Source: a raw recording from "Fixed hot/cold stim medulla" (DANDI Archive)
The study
The authors image live larval zebrafish by two-photon microscopy while the water flowing past is warmed and cooled, asking how medulla neurons represent hot and cold. Planes were recorded one after another, each during its own run of the same sequence of about 18 min.

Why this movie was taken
It is one plane of that collection, aimed at the medulla (hindbrain); neighbouring regions may be included. The larva is 5 days old, nac -/-; Elavl3-H2B:GCaMP6s. The indicator is in neuronal nuclei: each small spot is a nucleus, brighter when its neuron is active. One grey panel, 171 frames, 0-1068 s, each a 6.3 s average of 15 raw frames, so fast events are blurred; 0.893 µm pixels, smoothed, fixed contrast, gamma 0.75, no motion or bleaching correction. Speckle is photon noise; focus may drift; orientation is not given. Approximate temperatures: 24.5 °C at first; cooling 41-84 s (to 20.2); warming 84-112 (23.9), 144-169 (28.5) and 200-225 s (31.3); cooling 314-420 s (20.5), drifting to 18.9 by 503 s; warming 503-553 (23.9) and 633-673 s (30.2); cooling 740-821 (25.7) and 877-936 s (19.7); warming 985-1016 s (26.2); cooling 1031-1057 s (25.5); warming to 26.9 at the end.

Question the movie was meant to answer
Does the fluorescence of nuclei in this plane change with water temperature, and if so, which nuclei, where and when?

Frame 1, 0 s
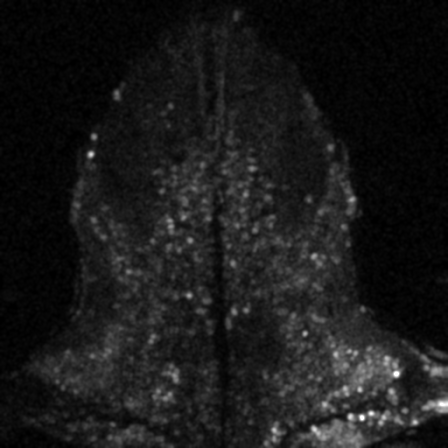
This is the hindbrain of a 5-day-old larva, two mirror-image halves packed with neurons on either side of a nucleus-free midline. The tissue tapers at one end, probably toward the spinal cord, and flares at the other, probably toward the rostral hindbrain and neighbouring regions; the orientation is inferred from shape. Dark patches beside the cell-rich columns are probably neuropil, where axons and dendrites meet and H2B-tethered GCaMP6s is absent.

When a neuron fires, calcium enters the cell and reaches its nucleus, where GCaMP6s brightens and then fades over seconds. From other work, larval skin temperature is sensed by trigeminal and other somatosensory neurons, whose central axons enter the hindbrain; medullary neurons can then turn heat or cold, absolute level or rate of change, into signals that adjust swimming. The coming warming and cooling steps test which of these the nuclei follow.

At about 24.5 °C, before any stimulus, most nuclei are dim, with scattered brighter ones along both sides of the midline and a dense bright group in one flared lateral region. The opposite side is dimmer, which may only reflect a tilted plane. A single frame cannot separate ongoing firing from high indicator expression, so this serves as the baseline.

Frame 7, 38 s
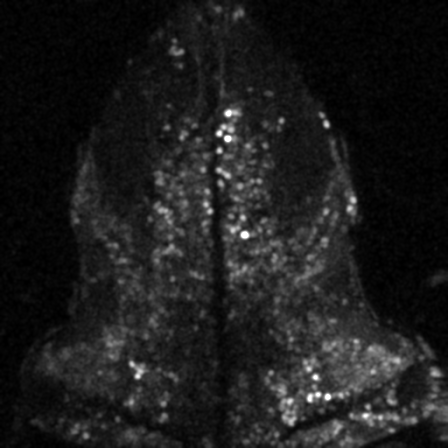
A set of neurons beside the midline becomes active together at the end of this interval. Between 31 and 38 s many nuclei there brighten in one step, most strongly in a cluster toward the tapered end, on one side, and in one large nucleus farther along that side. Some partners across the midline and small groups in both flared regions also rise. The positions barely change in this step, so calcium entry explains it better than tissue movement.

The cause is open: cooling begins at about 41 s, and this averaged frame may include its onset, but a spontaneous burst, perhaps linked to a swim attempt, would look similar. Some of these cells were already bright at 13-25 s and dimmed by 31 s, so they have ongoing activity without a temperature step.

The earlier changes are mostly different: from 0 to about 19 s the nuclear pattern and tissue outline shift as the focal plane settles, bringing new cells into view. The frames at 19-31 s are therefore a better baseline than 0 s.

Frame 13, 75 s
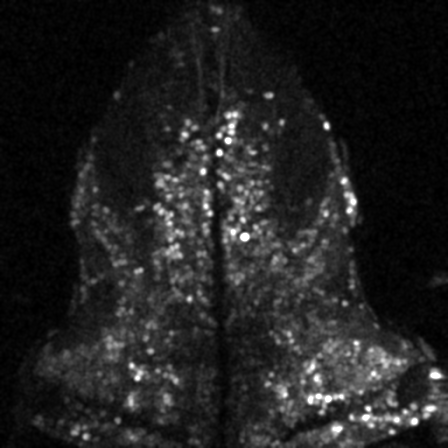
Cooling recruits neurons in stages, across both the medullary columns and the flared regions. The 38 s midline burst fades by 44-50 s, but as the water falls below about 23 °C the columns brighten again at 57-63 s, dip at 69 s and peak at 75 s, about 60% above their 50 s level on one side and 80% on the other. Lateral landmarks hold their places across that last step, so calcium entry explains it better than refocusing.

Two patterns overlap. The cluster toward the tapered end, the large paramedian nucleus and their partners across the midline fire as a sharp burst at 75 s, repeating the 38 s ensemble; recurrence favours a shared, intermittent drive, perhaps linked to swim attempts. The flared regions instead climb more gradually through the cooling, by about 20% on the brighter side and 30% opposite by 75 s, a time course closer to the water temperature.

That makes a cold-linked response plausible, but one cooling cannot separate it from arousal. Around 38-63 s the plane also shifts, so the fading of one tight flared-region group after 57 s may not be purely activity.

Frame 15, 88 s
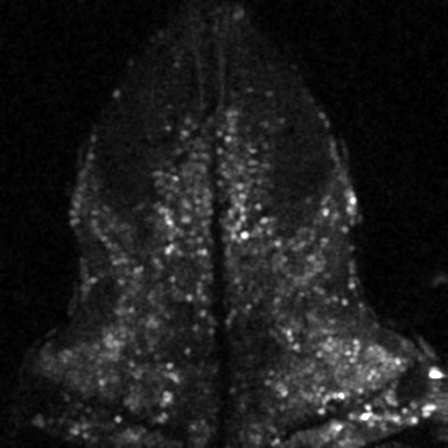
The midline ensemble falls quiet again, so its second firing was another brief burst rather than a sustained response to cold. Most of the loss comes by 82 s, while the water is still near its coldest and before warming starts at about 84 s, so warming did not switch these neurons off. The cluster toward the tapered end dims sharply and fades further by 88 s, along with partners across the midline. This speed fits calcium clearing from nuclei after firing stops, with GCaMP6s adding several seconds of lag.

The broader flared-region activity behaves differently: on both sides it holds its level through 82 s, when the midline burst has already collapsed, and falls only by 88 s, around the turn to warming. Those neurons may follow cold or cooling more closely than the midline ensemble does.

The large paramedian nucleus dims but stays among the brightest, perhaps because it keeps firing or holds more indicator. A slight plane shift probably accounts for part of the losses. No clear warming-activated group appears by 88 s, but only about 4 s of warming have passed, too little to exclude one.

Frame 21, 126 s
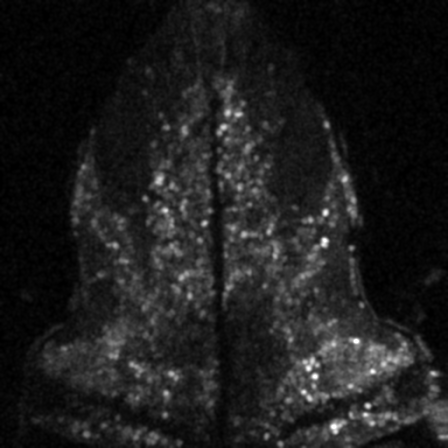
The midline ensemble fires again during the warming, and after that a change of depth accounts for much of the new pattern. Having faded by 88 s, the cluster toward the tapered end brightens at 94 s and is strong at 101 s, well into warming, with the large paramedian nucleus bright beside it. Cold is therefore not required for these cells to fire, which supports an intermittent motor or arousal drive.

By 107 s the cluster and large nucleus have dimmed, as two lateral nuclei on the same side become bright and remain so to 126 s. Sustained firing at the new temperature could explain that pair, but many surrounding nuclei also change, so refocusing is just as plausible.

After warming ends at about 112 s, cells at the inner edge of the brighter flared region form a bright cluster at 126 s, while both medullary columns brighten in the same step. A shared rise of this kind suggests a brief burst of firing. Midline nuclei also appear farther into the tapered end, where fibre-like streaks had been, so refocusing could contribute. No group can yet be called warming-activated.

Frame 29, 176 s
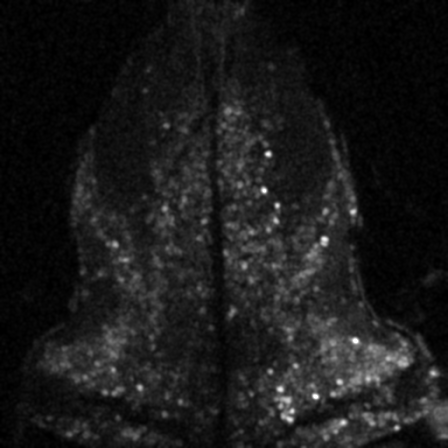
A row of neurons along the outer edge of the medial column, beside the neuropil on the brighter flared side, becomes the best candidate so far for a warming response. Only isolated spots mark this edge at 157 s; several bright nuclei line it at 170 s, as warming ends, and the two nearest the tapered end are brighter still at 176 s. Calcium entry is likely, since lateral landmarks barely move, but no mirror-image row appears and other nuclei change too, so refocusing could contribute.

Meanwhile the midline neurons dim, especially on the opposite side. That could reflect less firing, but the loss of a medial group in the opposite flared region by 170 s suggests some depth change.

The 126 s flared-region cluster is mostly gone by 132 s, before warming, and does not return at 151-157 s, weakening the idea that warmth drives it. The group bright at 176 s lies closer to the midline and is probably different cells. One of the lateral pair stays bright throughout, so it tells little about temperature.

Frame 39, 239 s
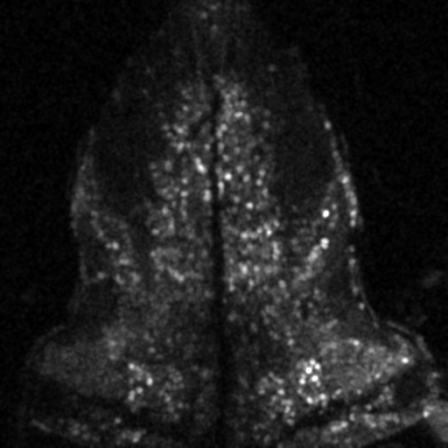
Two mirror-image groups of neurons at the inner edges of the flared regions brighten after the warming to about 31.3 °C, making a bilateral warmth-linked response plausible. They are modest at 220 s. On the brighter side a few nuclei stand out at 226 s, as warming ends, and a tight cluster is strong by 239 s; the opposite group is weaker. Nuclei in both midline columns also brighten between 226 and 239 s while landmarks hold nearly still, so calcium entry probably contributes. Because the clusters rise together with the columns, arousal or a swim-related drive could explain them as well as heat.

The brighter cluster resembles the 126 s one, but midline nuclei again reach farther into the tapered end, as they did then, so a similar depth may simply re-expose the same cells.

The outer-edge row behaves like a transient. It starts to dim between 176 and 182 s with the view little changed, as the temperature levels off, and is faint by 188 s when the view shifts. It partly returns at 201-207 s, when the view resembles 176 s again and warming has just resumed. That suits cells driven by warming more than by steady warmth, although depth also affects how well they show.

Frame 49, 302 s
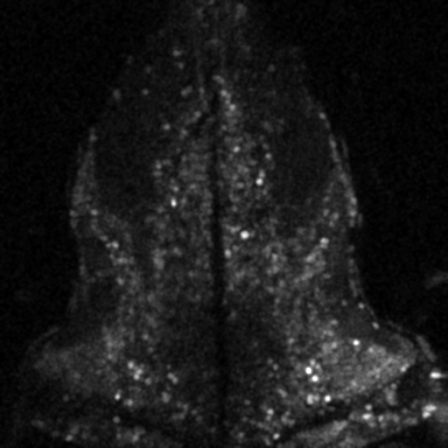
With the water warm and no new step, the columns and the flared-region clusters part company. Both midline columns dim by 251 s, but at the inner edge of the brighter flared region the same half-dozen nuclei stay bright from 239 s through 283 s and most are still visible at 302 s, with a weaker group opposite. Because these cells outlast the column activity, one brief arousal burst is a less complete explanation; sustained warmth-linked firing is plausible, as is strong indicator in cells held at this depth.

One paramedian nucleus on that side jumps between 251 and 258 s and is bright again at 302 s among faded neighbours; prolonged firing is likely, but no temperature step triggers it. More nuclei beside the midline, on both sides, are bright at 264-283 s and mostly fade by 289 s, resembling the earlier intermittent bursts.

Refocusing still contributes: a nucleus in the opposite column is visible at 251-258 s, missing at 270-283 s, and back at 302 s. One of the lateral pair drops out at 251 s and is briefly back at 264 s while its neighbour remains, so the pair does not report warmth together.

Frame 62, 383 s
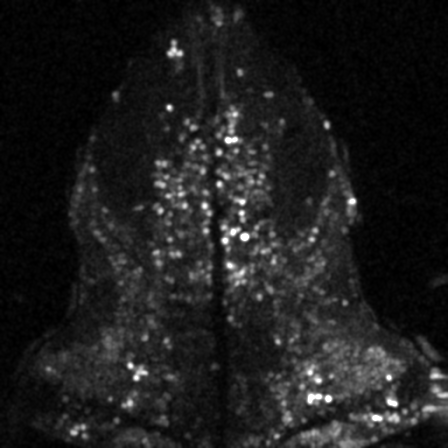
Neurons in both medullary columns become strongly active as the water cools, making this the best candidate so far for a cooling response. Little changes through 339 s, about 25 s into cooling. More nuclei stand out by 358 s, and a sharp bilateral rise follows between 371 and 383 s, with a trio near the tapered end also flaring. In that step, the large paramedian nucleus and the flared-region clusters hold their places, so calcium entry probably explains much of it.

The delay would suit neurons responding to accumulated cooling or passing a cold threshold, rather than to its onset, but another intermittent motor or arousal burst is possible. Refocusing also contributes: from about 339 s the pattern shifts, and by 383 s fibre-like streaks replace nuclei toward the tapered end.

The paramedian nucleus, bright since 258 s, brightens further, so it does not simply report warmth. Likewise, bright flared-region clusters on both sides during cooling weaken the earlier warmth interpretation, if these are the same cells.

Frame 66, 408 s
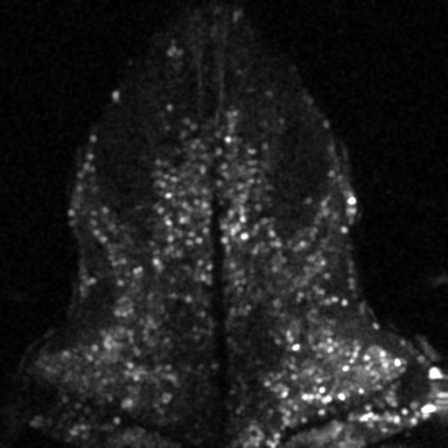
Neurons in the brighter flared region fire together at the end of this interval, about 90 s into the cooling, while the medullary surge of 383 s subsides. Between 402 and 408 s, many nuclei scattered through this dense group brighten in one step, with weaker changes in the mirror-image region. The plane wavers, but at 390-396 s, when a similar set of nuclei was in view, these cells were dimmer, so calcium entry explains the step better than depth alone. Their dense packing might suit cerebellar granule cells, though their identity is uncertain. Strong cooling could recruit them, but so could a motor or arousal burst; one frame cannot show whether the response lasts.

The medullary columns and the trio near the tapered end dim by 390-396 s. They recover only partly at 402 s as the earlier view returns, so reduced firing probably adds to refocusing. Because the water is still cooling, this weakens 383 s as a sustained cold response. The large paramedian nucleus also dims but remains visible.

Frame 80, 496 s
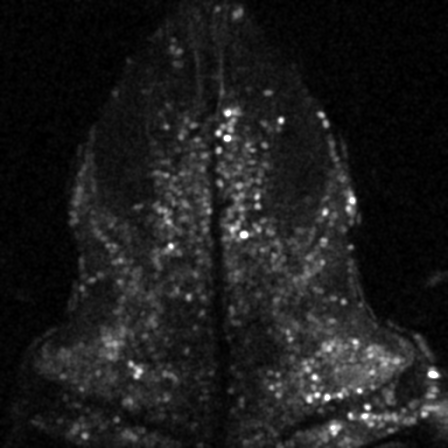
The flared-region neurons keep recruiting as cooling ends, then wind down while the water stays cold. After 408 s both sides climb together to a peak at about 434 s, half as bright again as before cooling on the brighter side and nearly twice as bright on the other. The plane is steady through this rise, so calcium entry explains it well. The medullary columns join with a second surge at 427 s, stronger on the side opposite the brighter flared region.

From 440 s the flared regions fade, losing about half the rise by 460 s and most of it by 496 s, even though the water drifts colder still, from 20.5 to 18.9 °C. Cold therefore does not simply make GCaMP6s brighter; firing winds down, because these neurons adapt or follow cooling more than cold itself. Slow depth drift also contributes late, as nuclei along the opposite tissue edge vanish.

The columns dim gradually too, mostly on the opposite side. Against this trend, the cluster beside the midline near the tapered end strengthens steadily from 446 to 496 s, and the large paramedian nucleus remains bright. Similar cells fired near the coldest point at 75 s, so cold may favour them, but they also fired at 38 s, when any cooling had barely begun, and at 101 s in warming water.

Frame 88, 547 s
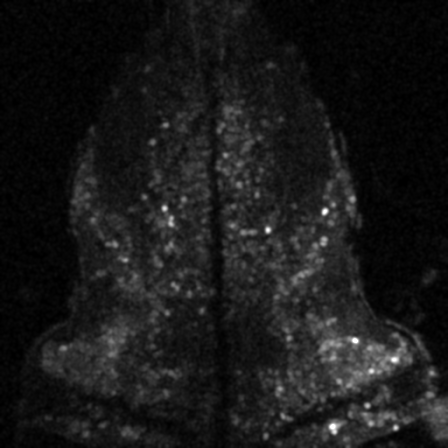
The warming water coincides with a change of depth that swaps much of the neuronal population in view, so this interval gives no clean on or off response. The midline cells near the tapered end and the large paramedian nucleus stay bright through 515 s, about 12 s into warming, then dim by 521-528 s. Release from cold-driven firing would fit, but by 540 s the large nucleus is faint, the fibre-like streaks fade and nuclei reach farther into the tapered end, so much of the loss is probably focal.

A closely similar view appeared at 119 and 132 s, just after the first warming, while streaks replaced nuclei during cooling at 383 s. Depth may therefore follow temperature, probably through thermal expansion of the preparation, and could mimic tuning in single nuclei.

Between 540 and 547 s, one nucleus lateral to the lost one brightens sharply beside unchanged neighbours, as do a few flared-region nuclei. Calcium entry is plausible there, but a single frame cannot establish a warming response.

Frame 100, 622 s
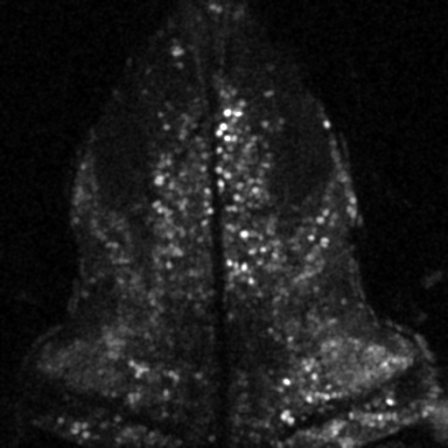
The midline ensemble near the tapered end and the large paramedian nucleus fire together twice, at 559 and 622 s, the first just after warming stops and the second after more than a minute near 24-25 °C without a step. Neither warming onset nor steady temperature explains this on/off pattern; intermittent motor or arousal drive fits better.

The first burst is over within one frame. In the second, many nuclei brighten sharply at 622 s, when the plane has also shifted slightly: the lateral nucleus dims and some flared-region cells change, much as they did at 559 s before returning by 572 s with nearly the same arrangement. Depth therefore adds to the change, but the breadth and strength of these rises, in cells that also fired at 38 and 75 s when the view was steady, point to real firing. A swim attempt could both recruit hindbrain neurons and move the brain, but no swimming is recorded here.

Between 572 and 609 s, the stable view shows no recruitment of the columns. These brief shifts come without a temperature step, so depth does not follow temperature alone. The lateral nucleus bright at 547 s is dimmer by 572 s, so its rise was not a sustained warmth response.

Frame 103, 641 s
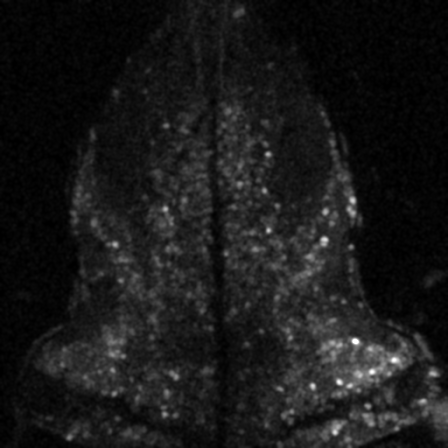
The midline ensemble fades around the start of warming at about 633 s, leaving the outer-edge row as the only likely warming response. The midline cells are slightly dimmer by 628 s, before the warming, and keep their places as they fade through 635 s, being nearly gone by 641 s. That graded loss in place fits calcium clearing after a burst, although fibre-like streaks and other nuclei emerge toward the tapered end, so the plane is also returning to its earlier position.

The outer-edge row beside the neuropil partly returns: one nucleus is strongly bright at 635 s and a few line the edge at 641 s. The same cells were dim at 603-616 s in a similar view, so depth alone does not explain them. This is the third rise of the row during or just after the start of warming, which strengthens a transient warming response, weaker here than at 176 s.

In the brighter flared region, several nuclei along its border stand out at 635-641 s, but similar ones were already bright at 597-609 s, before the midline burst and before warming. They are mostly the earlier view coming back, and the region as a whole hardly brightens, unlike its broad rise during cooling at 408-434 s.

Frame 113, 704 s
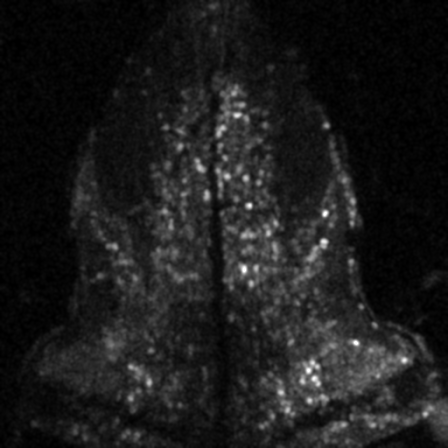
Two mirror-image groups at the inner edges of the flared regions become bright again after strong warming, repeating the 239 s pattern and strengthening the case for warmth-linked firing. Only a few nuclei show there at 672 s, as warming ends near 30 °C. By 685 s a cluster is clear on the brighter side, with a weaker partner opposite, and both persist to 704 s in warm water. The medullary columns also brighten by 685 s, dip at 691 s and recover by 704 s, while the cluster stays bright. That makes one shared arousal or swim burst a less complete explanation. Depth remains a rival: midline nuclei again reach farther into the tapered end, as at 126 and 239 s, and similar clusters appeared during cooling.

The scattered flared-region neurons bright at 641 s mostly fade by 672 s, before warming stops, so they do not track temperature level; a transient response or a passing depth change fits better. The outer-edge row is already largely gone by 653 s, weakening it further as a sustained warmth response.

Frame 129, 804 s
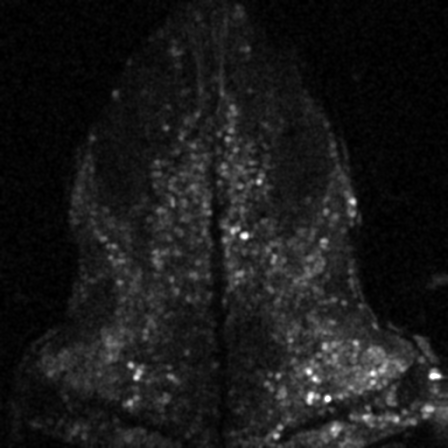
The medulla shows no clear cooling-onset response, because its population begins to change before the water does. The large paramedian nucleus, modest at 723 s, is bright by 735 s, about 5 s before cooling, and stays bright through 804 s. Fibre-like streaks meanwhile replace midline nuclei toward the tapered end, and a bright neighbour of the large nucleus is gone by 773 s, so a gradual depth change probably accounts for much of this swap. The columns flicker between dim and bright, notably at 767-773 s and 779-792 s, and are dim at 804 s, so no steady rise or fall follows the cooling.

The inner flared-region clusters persist on both sides well into cooling, though with altered arrangement, so the warmth interpretation I strengthened at 704 now looks weaker.

The flared regions as a whole stay near baseline. A few more nuclei stand out on the brighter side at 804 s, but the region brightens by only about 5%, far less than the rise of about a half at 434 s. The water is still near 27 °C, so cooling at this moderate speed is not enough by itself; these neurons may need colder water or a faster fall.

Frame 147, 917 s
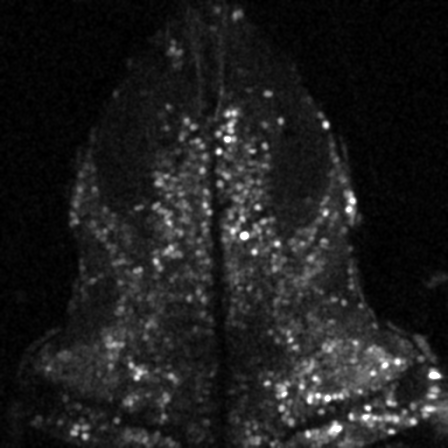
A broad cooling response appears in the second, deeper cooling, whereas the moderate one brings only bursts. As the first cooling ends, the midline ensemble, the large paramedian nucleus and the trio near the tapered tip brighten at 817-823 s, but they recur at 842 and 854 s while temperature only drifts, and reach no higher than the column activity seen in warm water around 716 s. The flared regions stay at baseline throughout. Intermittent motor or arousal drive explains this better than cooling. All is quiet from 861 to 898 s.

The next cooling starts at about 877 s, and nothing follows for nearly 30 s. From 911 s, as the water passes about 22 °C, both columns and both flared regions rise together, the columns by about 60% by 917 s. Many nuclei hold their places from 905 to 917 s as they brighten, so calcium entry explains the rise.

The flared regions also rose near 22 °C at 57-63 s and 402-408 s, although cooling had then lasted about 20 and 90 s. A cold level fits these unequal delays better than time since cooling began, and would explain the lack of response to the water at 25.7 °C. Arousal provoked by cold remains possible.

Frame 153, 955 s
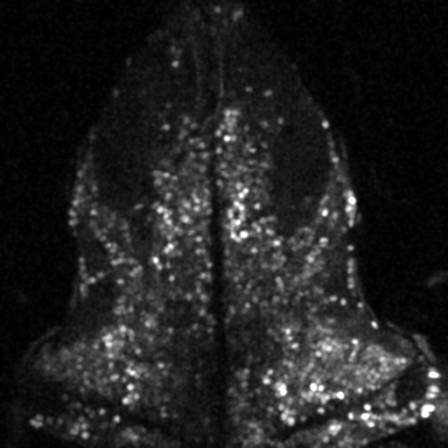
Neurons in both medullary columns and both flared regions stay active as cooling ends at about 936 s, and remain so to 955 s in water near 19-20 °C. The ensemble does not collapse, so this outlasts the 383 s surge, which subsided while the water was still cooling. The flared regions have climbed steadily since 911 s and are brightest at 955 s, about 40% above baseline on the brighter side and 70% on the other. The rise resembles the one that peaked at 434 s around the end of another deep cooling, so a bilateral cold-linked response gains support.

On the brighter side, a small ring of nuclei next to the large paramedian nucleus strengthens from 917 s and is clearest at 955 s, probably through calcium entry.

Over this steadier activity, the cluster toward the tapered end and the large nucleus pulse, bright at 924, 936 and 949 s and dimmer at 930, 942 and 955 s, with both columns pulsing alongside. Many cells keep their places as they dim and return, so repeated bursts are plausible, perhaps swim attempts made more frequent by cold. A small depth wobble may add to it, since some nuclei in the opposite column do the reverse.

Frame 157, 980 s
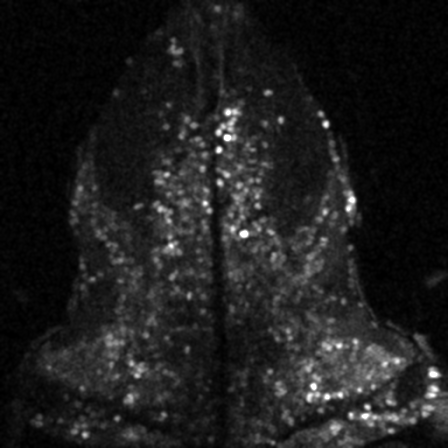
The broad medullary activity of 955 s winds down while the water stays near 20 °C, so sustained cold does not hold the whole ensemble on. Both columns and the mirror-image flared region dim by 967 s, well before warming begins at about 985 s. This weakens my 955 s suggestion of cold-sustained firing; adaptation, or the end of an arousal bout, would fit better.

A narrower set then comes up between 967 and 974 s and remains bright at 980 s: the midline cluster toward the tapered end, the large paramedian nucleus and a short row in the brighter flared region. Several midline cells keep their places as they brighten, so calcium entry probably contributes, as in the similar 75 s burst near the coldest point. No temperature step triggers it, however.

Depth also changes: the ring beside the large nucleus disappears at 974 s, as a small group near the tapered tip emerges. Part of this switch is therefore probably refocusing.

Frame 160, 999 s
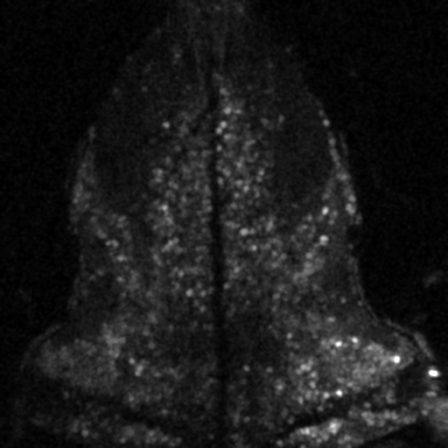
The midline ensemble outlasts the start of warming and then drops out in a single step, so warming onset did not immediately silence it. The cluster toward the tapered end dims slightly at 986 s and is bright again at 993 s, about 8 s into warming. By 999 s the cluster and the large paramedian nucleus have faded sharply, some of them still visible in place.

Release from cold-favoured firing would fit. The large nucleus also dimmed abruptly partway into warming at 107 s and around 521-540 s, so the pattern recurs. However, the group near the tapered tip disappears in the same step and surrounding nuclei are rearranged, so refocusing probably explains much of it; depth changes during warming could mimic cold tuning.

Against this dimming, a few isolated nuclei in the brighter flared region, already present at 980 s, brighten at 999 s. Calcium entry is plausible there, but one frame cannot establish a warming response.

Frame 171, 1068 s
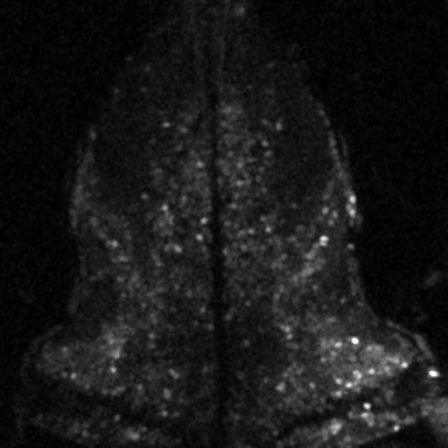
The midline ensemble fires once more in the warming water, then the medulla falls quiet. At 1011 s the cluster toward the tapered end and cells near the large paramedian nucleus brighten together, mainly on the brighter side, and by 1018 s they are gone. Firing this late in warming fits intermittent motor or arousal drive rather than cold, although the loss is abrupt and the plane shifts in the same step.

From 1030 s the plane is steadier, and the small cooling, which stays above 25 °C, evokes no broad surge in the columns or flared regions. Only a few cells stand out, notably two beside the midline in the opposite column at 1043 s, which dim by 1068 s.

A row of neurons along one border of the brighter flared region is brightest at 1062 s, as the slight last warming begins, and is already fading at 1068 s, while a persistently bright neighbour holds its place. Calcium entry is likely, but nuclei along this border were also bright at 597-609 s without warming. Overall, the three deep coolings each drew a bilateral response from the flared regions and columns; arousal is the main rival, because depth alone would not brighten both regions so widely.

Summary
In this larva, deep cooling makes many hindbrain neurons fire, on both sides of the midline. Calcium reaches their nuclei and brightens GCaMP6s, which lags and outlasts firing. Temperature signals probably arrive through somatosensory afferents, but swimming and arousal could drive the same cells.

The flared regions and both medullary columns brightened in all three deep coolings: at 57-82 s, at 402-440 s with a flared-region peak near 434 s, and at 911-955 s. At the two later peaks the flared regions gained 40-60% on the brighter side and 70-100% on the other. Each response then wound down, by 496 and 967 s while the water was still cold. A smaller group at the inner edge of the flared regions stayed bright in hot water at 239-302 and 685-735 s, and an outer-edge row brightened briefly with warming.

Over these, a midline ensemble fired in short bursts at many temperatures: 38, 75, 101, 559, 622, 817-854, 974-993 and 1011 s. The tissue also moved in depth as temperature changed, so single nuclei came and went.

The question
Yes for cold, at the level of regions. The flared-region rise began near 22-23 °C each time, although cooling had then lasted about 20, 90 and 30 s, so temperature level predicts it better than time since onset. Cooling to 25.7 °C gave no such rise. Depth alone is an unlikely cause: the same three rises occur in neighbouring planes of this fish (indices 11 and 14), each cutting different cells, and over the whole field in a second fish (85). A direct effect of cold on the indicator is unlikely too, because brightness fell while the water stayed cold or cooled further.

For individual nuclei, and for warmth, the answer is only suggestive. The inner clusters follow hot water twice, but in the same focal view both times, and they persist into cooling. The outer-edge row rose at 163-176, 201-207 and 628-641 s, during or close to the start of warming, and faded between 176 and 182 s with the view little changed. That suits a transient warming response, but it is a handful of cells on one side. Frames at 496 and 804 s differ in depth, so they cannot be compared cell by cell.

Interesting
The cold response fades in held cold. The neurons may adapt, or report cooling below a comfortable level, or reflect arousal that cold provokes. I am fairly confident of the response, less of its cause. Coolings of different speed to the same temperature, with tail-nerve recording and volumetric imaging, would separate these.

The dense flared-region neurons might be cerebellar granule cells, which in zebrafish lie in rostromedial and caudolateral lobes (PMC4599943). If so, cold would reach a circuit that adjusts movement. Confidence is low; a granule-cell marker would test it.

The midline ensemble is probably a motor or arousal network, more often active in cold but not dependent on it. Two of its bursts, at 559 and 622 s, came with a slight shift of the brain, as a swim attempt would produce. Recording swimming at constant temperature would show whether burst and movement go together.

